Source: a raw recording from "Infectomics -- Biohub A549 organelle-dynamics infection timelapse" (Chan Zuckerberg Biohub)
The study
Live A549 human lung adenocarcinoma cells carrying fluorescent reporters are filmed on Mantis, a combined label-free and light-sheet microscope. With this marker the archive holds 45 dengue fields (MOI 5, five wells) and 9 uninfected control fields (one well).

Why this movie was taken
It is one field of many in a collection made to follow organelles and cell state during infection; it was not chosen for what it shows. This is well A3, dengue virus, MOI 5. Left panel: fluorescence, green = G3BP1 (cytosolic; gathers in stress granules), magenta = pAL40, a viral infection reporter. From general knowledge, not the record, such sensors are anchored in the endoplasmic reticulum and move into the nucleus when cut by the viral protease. Right panel: label-free phase of the same field, one plane. 67 frames, 30 min apart, 5 to 38 h after infection (taking the archive's 'hours post perturbation' as the first frame); 0.227 µm per pixel. Fluorescence is a projection that may not span the full cell depth, shown at gamma 0.7 with fixed contrast; the brightest parts can saturate. Bleaching, drift and focus are uncorrected.

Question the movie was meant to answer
Do the distributions of G3BP1 and the infection reporter, and the cells' shape and number, change over this period, and if so when and in which cells?

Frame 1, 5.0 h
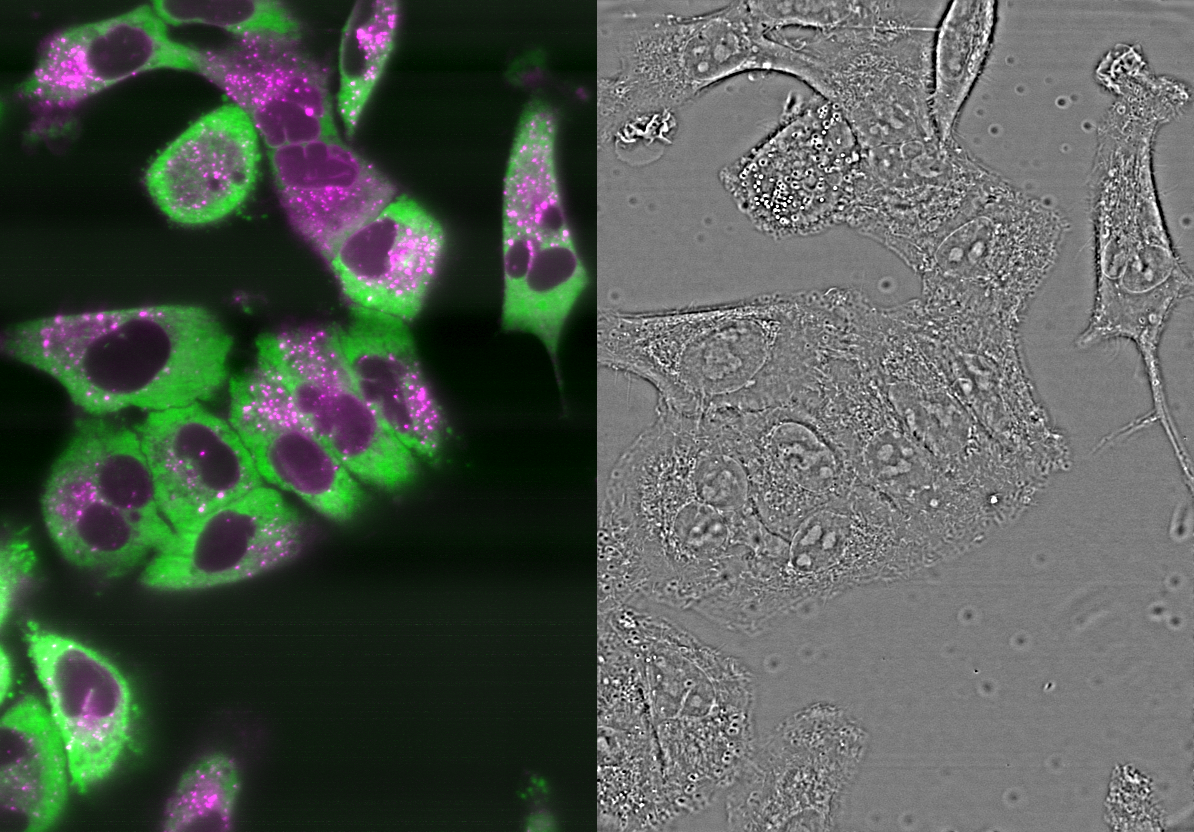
These are A549 lung epithelial cells early in a dengue infection. Dengue enters by endocytosis, and its RNA genome is translated at the endoplasmic reticulum into a polyprotein cut partly by the viral NS2B-NS3 protease. A sensor of pAL40's presumed type stays on the ER until that protease frees it to enter the nucleus, which begins about 8 h after dengue infection in another cell line (PMC9640912), so nuclear gain would report protease activity in that cell. G3BP1 is an RNA-binding protein, normally dispersed in the cytosol. When stress kinases stall translation, it condenses with idle mRNA into stress granules, which dengue is known from other work to restrain (PMC6613768). The movie therefore asks which cells show protease activity, whether they form granules, and whether they survive.

At 5 h G3BP1 is smooth through the cytosol and excluded from nuclei, with no convincing stress granules. Most nuclei hold less pAL40 than the cytoplasm around them, as in uninfected fields of the same age; the reporter sits mainly in juxtanuclear puncta, perhaps lysosomes or aggregates, which uninfected cells also carry. A few nuclei are moderately brighter, but expression varies (two adjoining upper cells have almost no G3BP1 signal) and some uninfected nuclei are as bright, so this is not evidence of cleavage. The cells are mostly spread, with intact nuclei and nucleoli in phase; one compact cell is packed with vesicles or droplets of unknown cause.

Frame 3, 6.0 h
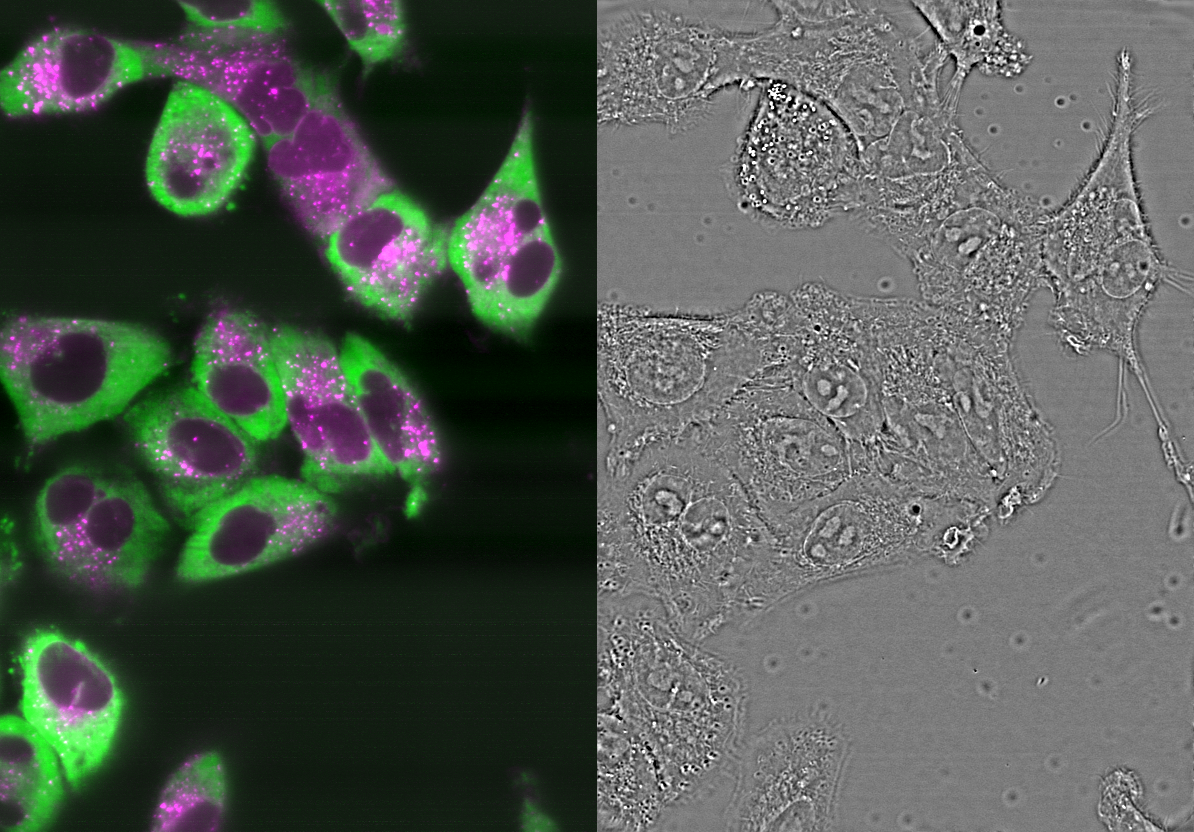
The cells are still mainly migrating and remodelling their edges, with no clear sign yet of viral protease activity or stalled translation. G3BP1 remains diffuse and excluded from nuclei, and pAL40 stays largely in cytoplasmic puncta. The moderately bright nuclei do not brighten steadily, and those in the central island look no brighter or slightly dimmer as the cells rearrange. This favours differences in expression or overlap between cells over early cleavage.

Actin-driven protrusion probably explains the crumpled ruffles that appear at the island's free margin by 5.5 h and have changed position by 6 h. Some contain G3BP1, as expected for cytosol carried into folded membrane; these are not stress granules. The elongated cell outside the island broadens and touches the lower cell of the upper chain. G3BP1-poor gaps open between island cells, but phase still shows material spanning them, so thin lamellae probably persist. The vesicle-filled cell remains intact, and no cell visibly dies.

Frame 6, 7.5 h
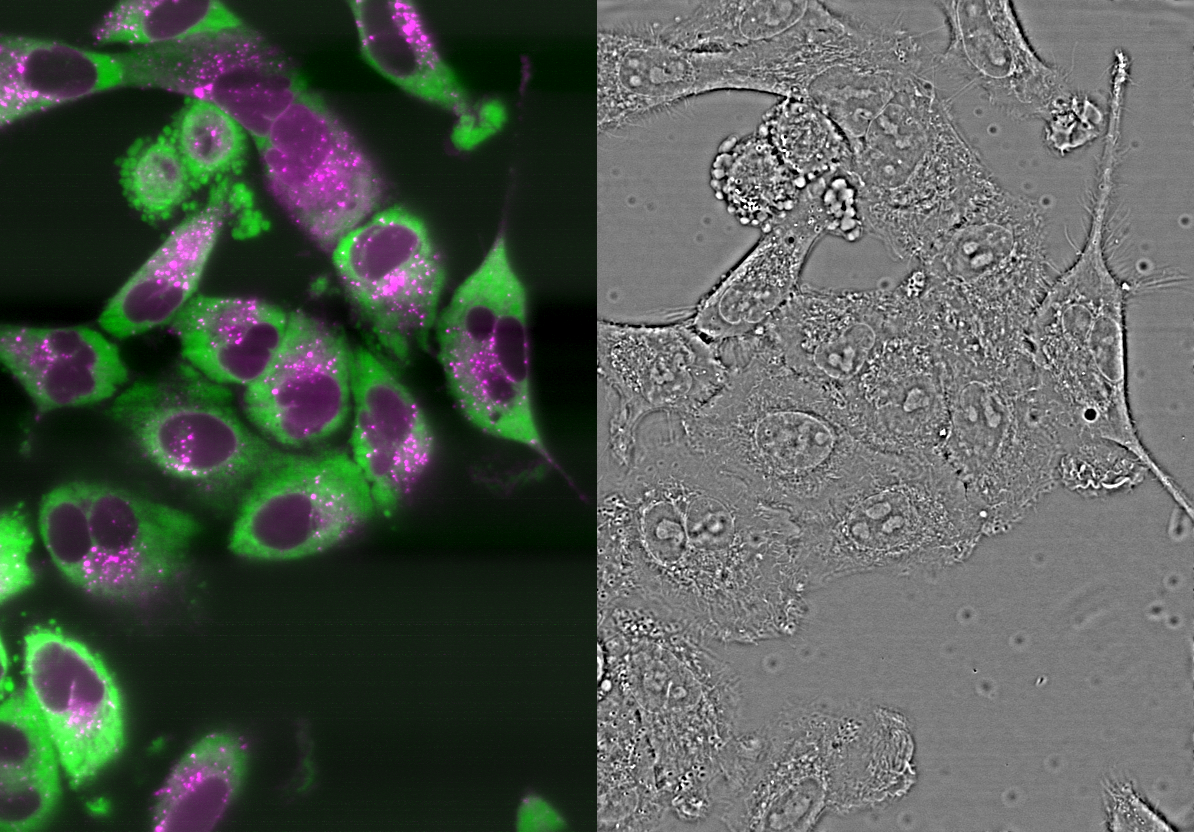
Two cells complete mitosis, so early in this infection at least some cells are still cycling rather than dying. The compact vesicle-filled cell and the large cell at the island's edge have both rounded by 6.5 h. G3BP1 then fills the former nuclear area, as expected when the nuclear envelope breaks down and cytosol mixes in. The island cell has split by 7.0 h and the compact cell by 7.5 h, so the compact cell's rounded shape was at least partly preparation for division.

The new daughters bleb heavily, probably from cortical contractility during mitotic exit, and the G3BP1-filled beads around them are blebs, not stress granules. By 7.5 h the island daughters are respreading, one elongating toward the newer pair, and G3BP1 is again excluded from their nuclei. The daughters inherit pAL40 puncta without clear nuclear enrichment. A neighbouring island cell also retracts and blebs at 6.5 h, then respreads without dividing. No convincing sign of protease activity appears yet.

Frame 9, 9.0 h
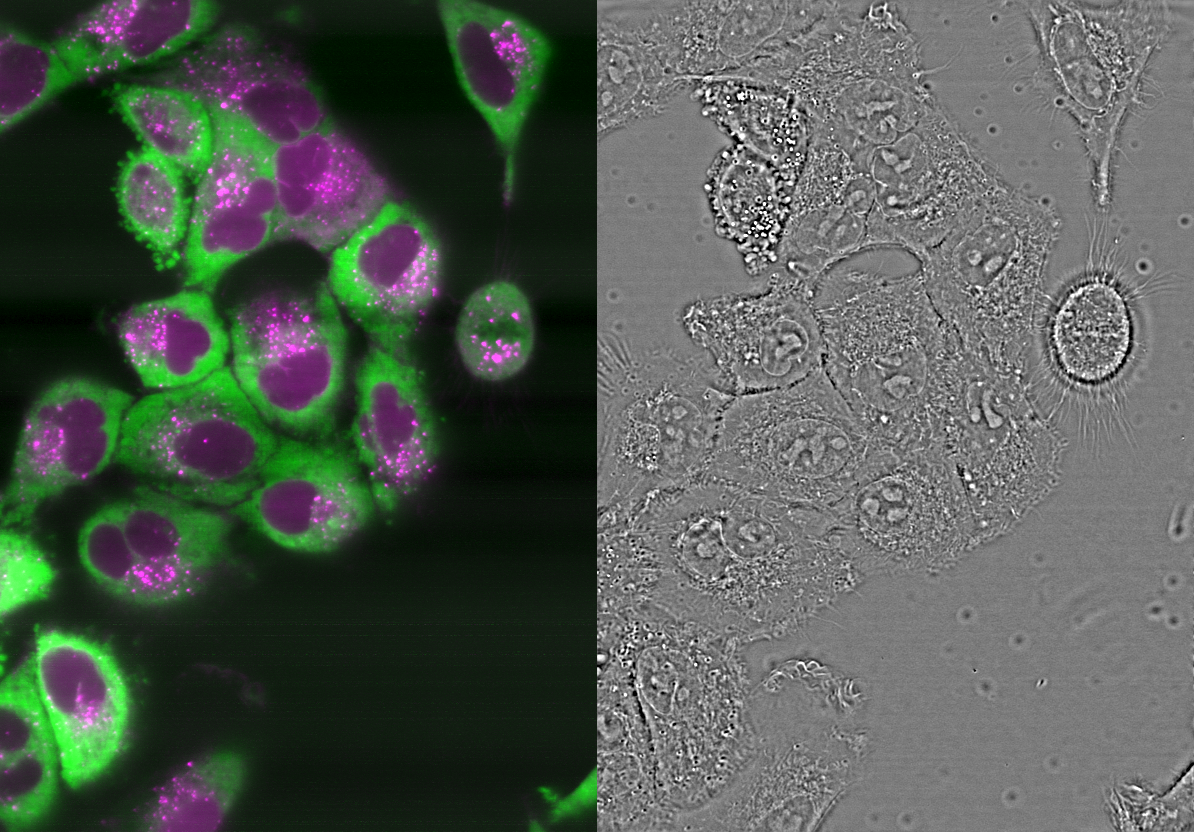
A third cell enters mitosis, so this field is still proliferating at 9 h after infection, just as the first nuclear pAL40 gain appears. The elongated cell outside the island is spread at 8.5 h and round by 9.0 h, anchored by retraction fibres. Its separate-looking nuclear profiles, either several nuclei or lobes of one, are gone. G3BP1 fills the cell except for a central band, probably chromosomes aligned on a metaphase plate. Its bright puncta are pAL40 carried on either side of the band, not stress granules.

The two newest daughters are leaving mitosis more slowly. Their blebs shrink as they flatten, one ahead of the other, and G3BP1 is now excluded from re-formed nuclei. The elongated older daughter spreads, pulls in its tail and wedges between them and the G3BP1-poor cells. Neighbouring cells enclose and narrow the remaining gap, partly with lamellae too thin to show much G3BP1.

Between 8.5 and 9.0 h the typical interphase nucleus comes to match or exceed its surrounding cytoplasm in pAL40, and one cell of the island's free edge about doubles. Nuclei of uninfected cells stay below their cytoplasm at this age, so this is the probable onset of viral protease activity, though still small and uneven.

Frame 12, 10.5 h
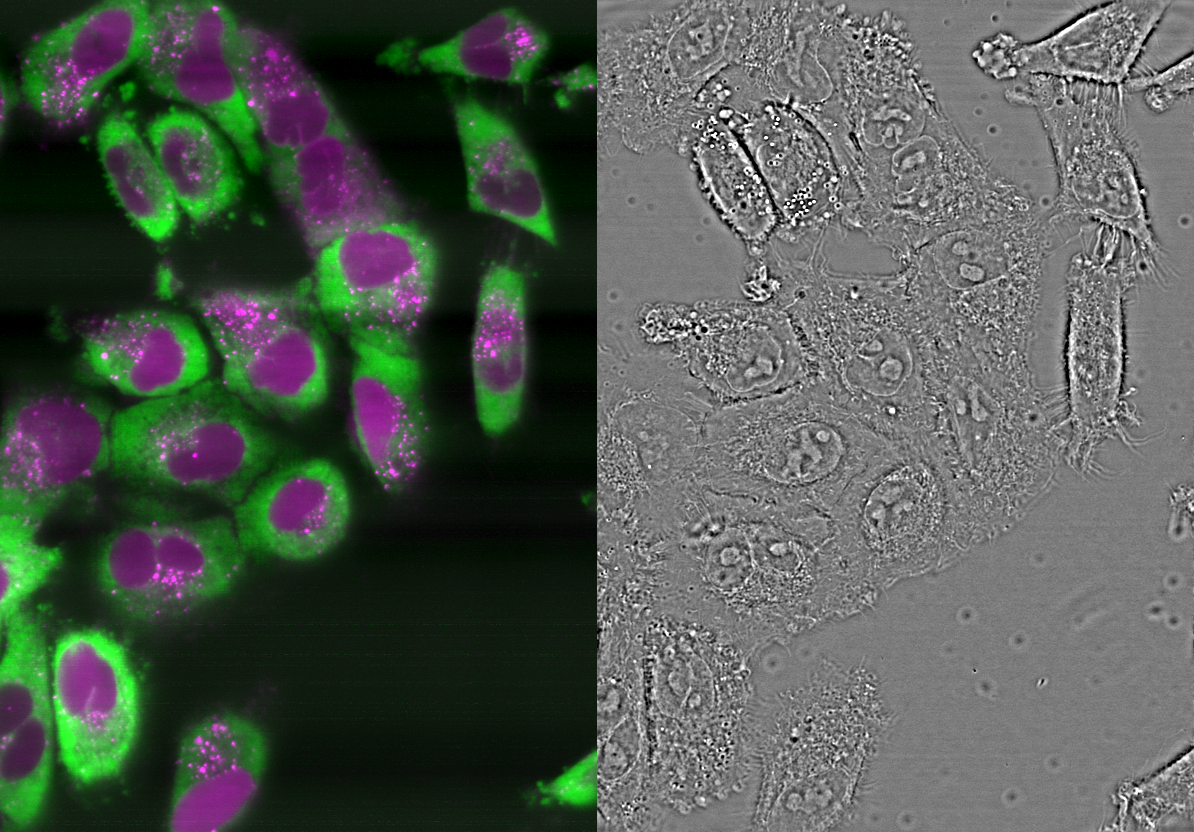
The viral protease is now probably active in most interphase cells, while the third dividing cell finishes mitosis. Its chromosomes separated across the earlier plate: by 9.5 h two daughters, blebbing mainly at their outer ends, are joined by a thin bridge, with pAL40 puncta clustered beside re-forming nuclei. The daughters then respread, one lengthening while the other flattens and touches the elongated neighbour. G3BP1 is largely excluded from their nuclei again.

Nuclei across the field gain diffuse pAL40 over successive frames, including those at the island's free edge, in the upper chain and in the G3BP1-bright cell at the lower left. By 10.5 h the typical nucleus holds about twice the signal of its surrounding cytoplasm, against less than its cytoplasm at 7.5 h. Uninfected fields show no such shift, and the new daughters stay dimmer, so a uniform imaging change is unlikely. The timing fits the roughly 8 h onset reported for a similar dengue sensor (PMC9640912).

The vesicle-filled daughters lose most of their blebs and lie side by side, while the older daughter moves away from the gap. G3BP1 remains diffuse, without convincing stress granules, and no cell visibly dies.

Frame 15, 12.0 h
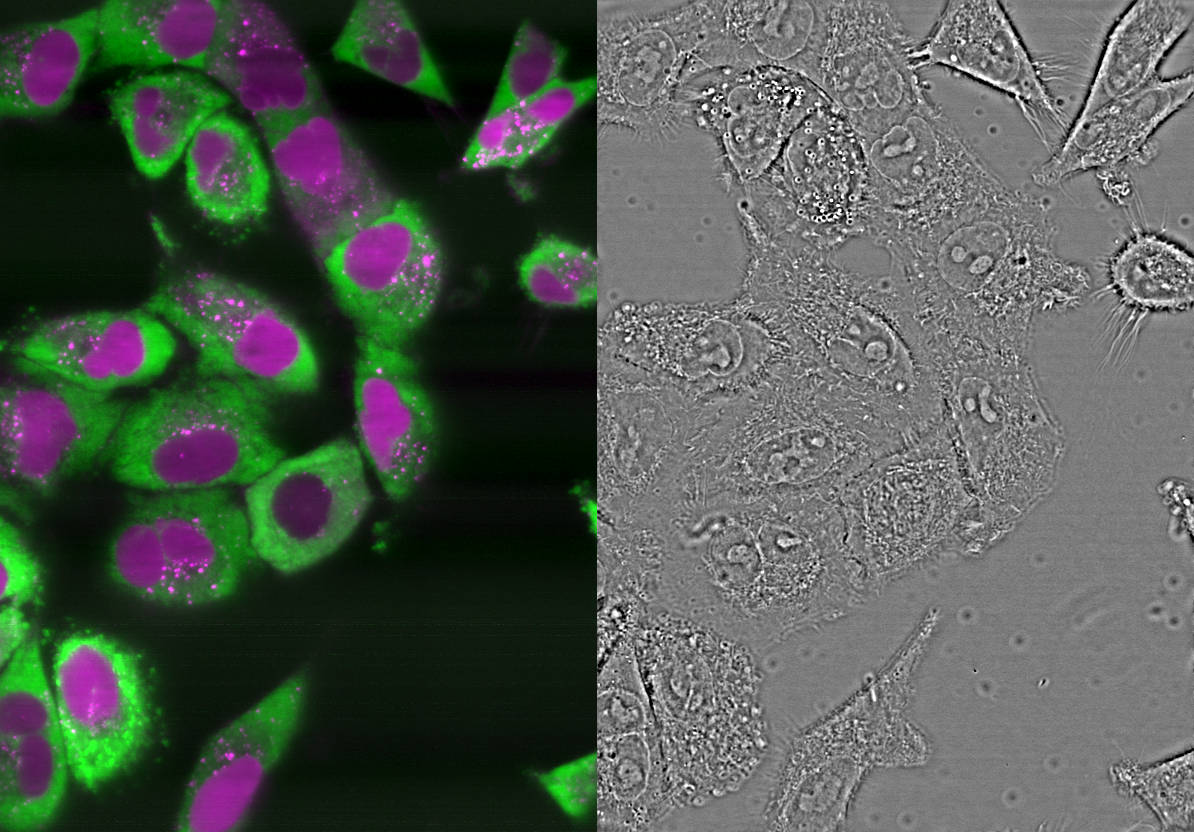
The nuclear pAL40 gain continues, as expected if the viral protease keeps freeing the sensor for import. By 12.0 h the typical nucleus is nearly three times as bright as its surrounding cytoplasm, partly because the cytoplasmic puncta thin out, and uninfected cells show no comparable change. The gain is strong in the upper and outer cells of the island's free edge and smaller in the central cell. Nearby nuclei differ, as expected if infection advances at different rates in different cells, though expression and nuclear shape also vary.

One cell at the island's lower edge changes abruptly between 11.5 and 12.0 h. Its nucleus loses pAL40, its puncta fade, and its cytosol turns paler, as if reporter has spread through it; its nucleoli also disappear in phase. The nuclear envelope has probably become leaky, through mitotic entry or damage. G3BP1 is still largely excluded and the cell has not rounded, so neither is established.

An outer elongated cell, probably a recent daughter, contracts into a ball on retraction fibres but keeps its nucleus, so this is not yet mitosis. G3BP1 forms no convincing stress granules; beads around the lower cell look like surface blebs.

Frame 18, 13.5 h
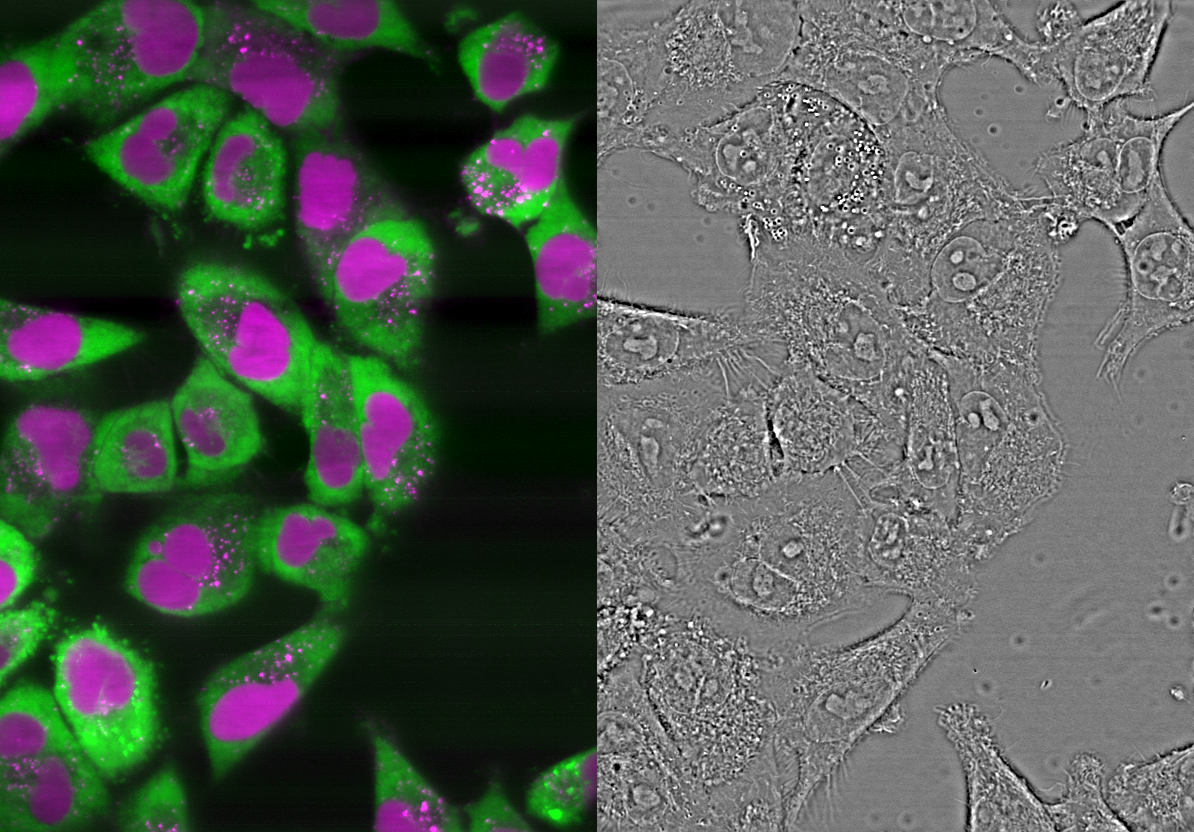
Two more island cells divide, and their divisions show that much of the nuclear pAL40 is a soluble pool. The lower-edge cell whose nucleus leaked at 12.0 h is two blebbing daughters by 12.5 h, so that leak was mitotic entry, not damage. The central cell follows: at 13.0 h pAL40 has left its nucleus, the cytosol is paler and a G3BP1-poor band probably marks chromosomes; by 13.5 h it is two cells. The earlier daughters regain nuclear pAL40 within 30 minutes, and the newest pair is refilling, presumably by import. An intact ER-anchored sensor should not behave this way, and uninfected nuclei never fill like this, so cleavage before division is likely.

Non-dividing nuclei, including those at the island's free edge, keep brightening, which supports continuing protease activity. Division dims and resets this signal, so low pAL40 in new daughters need not mean no infection.

The outer contracted cell respreads with its nucleus intact, without dividing. G3BP1 stays smooth in most cells, but a cell at the lower border has bright foci by 13.5 h that could be the first stress granules.

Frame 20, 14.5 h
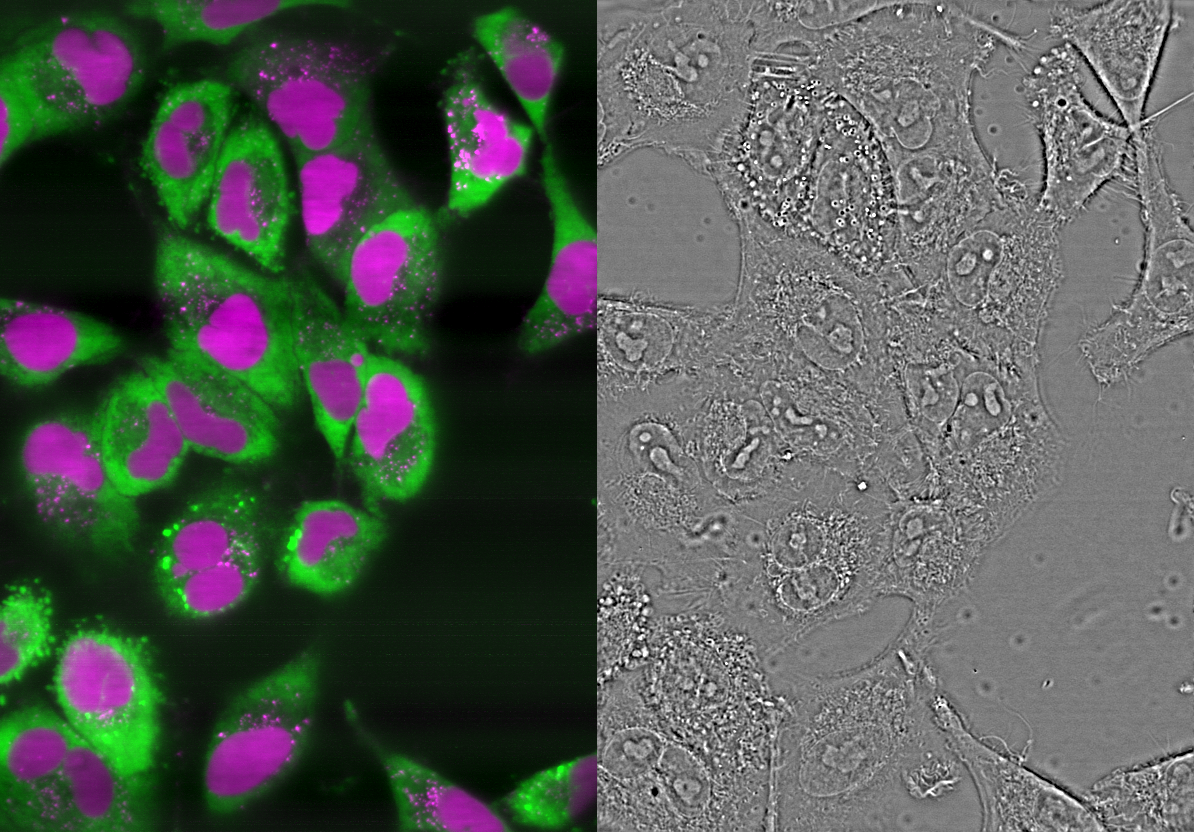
Stress granules are probably forming in two neighbouring cells below the island, a likely sign of stalled translation. The cell with two nuclear profiles has mostly smooth G3BP1 at 13.5 h, small foci at its edge by 14.0 h and larger, rounder ones by 14.5 h. Its remaining cytosol is paler, as expected if dispersed G3BP1 condenses with idle mRNA. The neighbour, a daughter of the 12.5 h division, gathers similar foci on the facing side of its nucleus. Phase shows no matching blebs, though folds or surface beads are not excluded; uninfected cells bead at their edges but show no such clusters inside. Viral double-stranded RNA activating PKR is one possible trigger; other stresses could do the same.

Both cells hold nuclear pAL40, but so do brighter cells without foci, so nuclear reporter alone does not predict granules. The newest daughters have respread, regained nucleoli and refilled their nuclei with pAL40 by 14.0 h, supporting rapid import. The sister of the granule-bearing daughter has a small pAL40-labelled body beside its nucleus by 14.0 h, probably a micronucleus left by that division. No cell visibly dies.

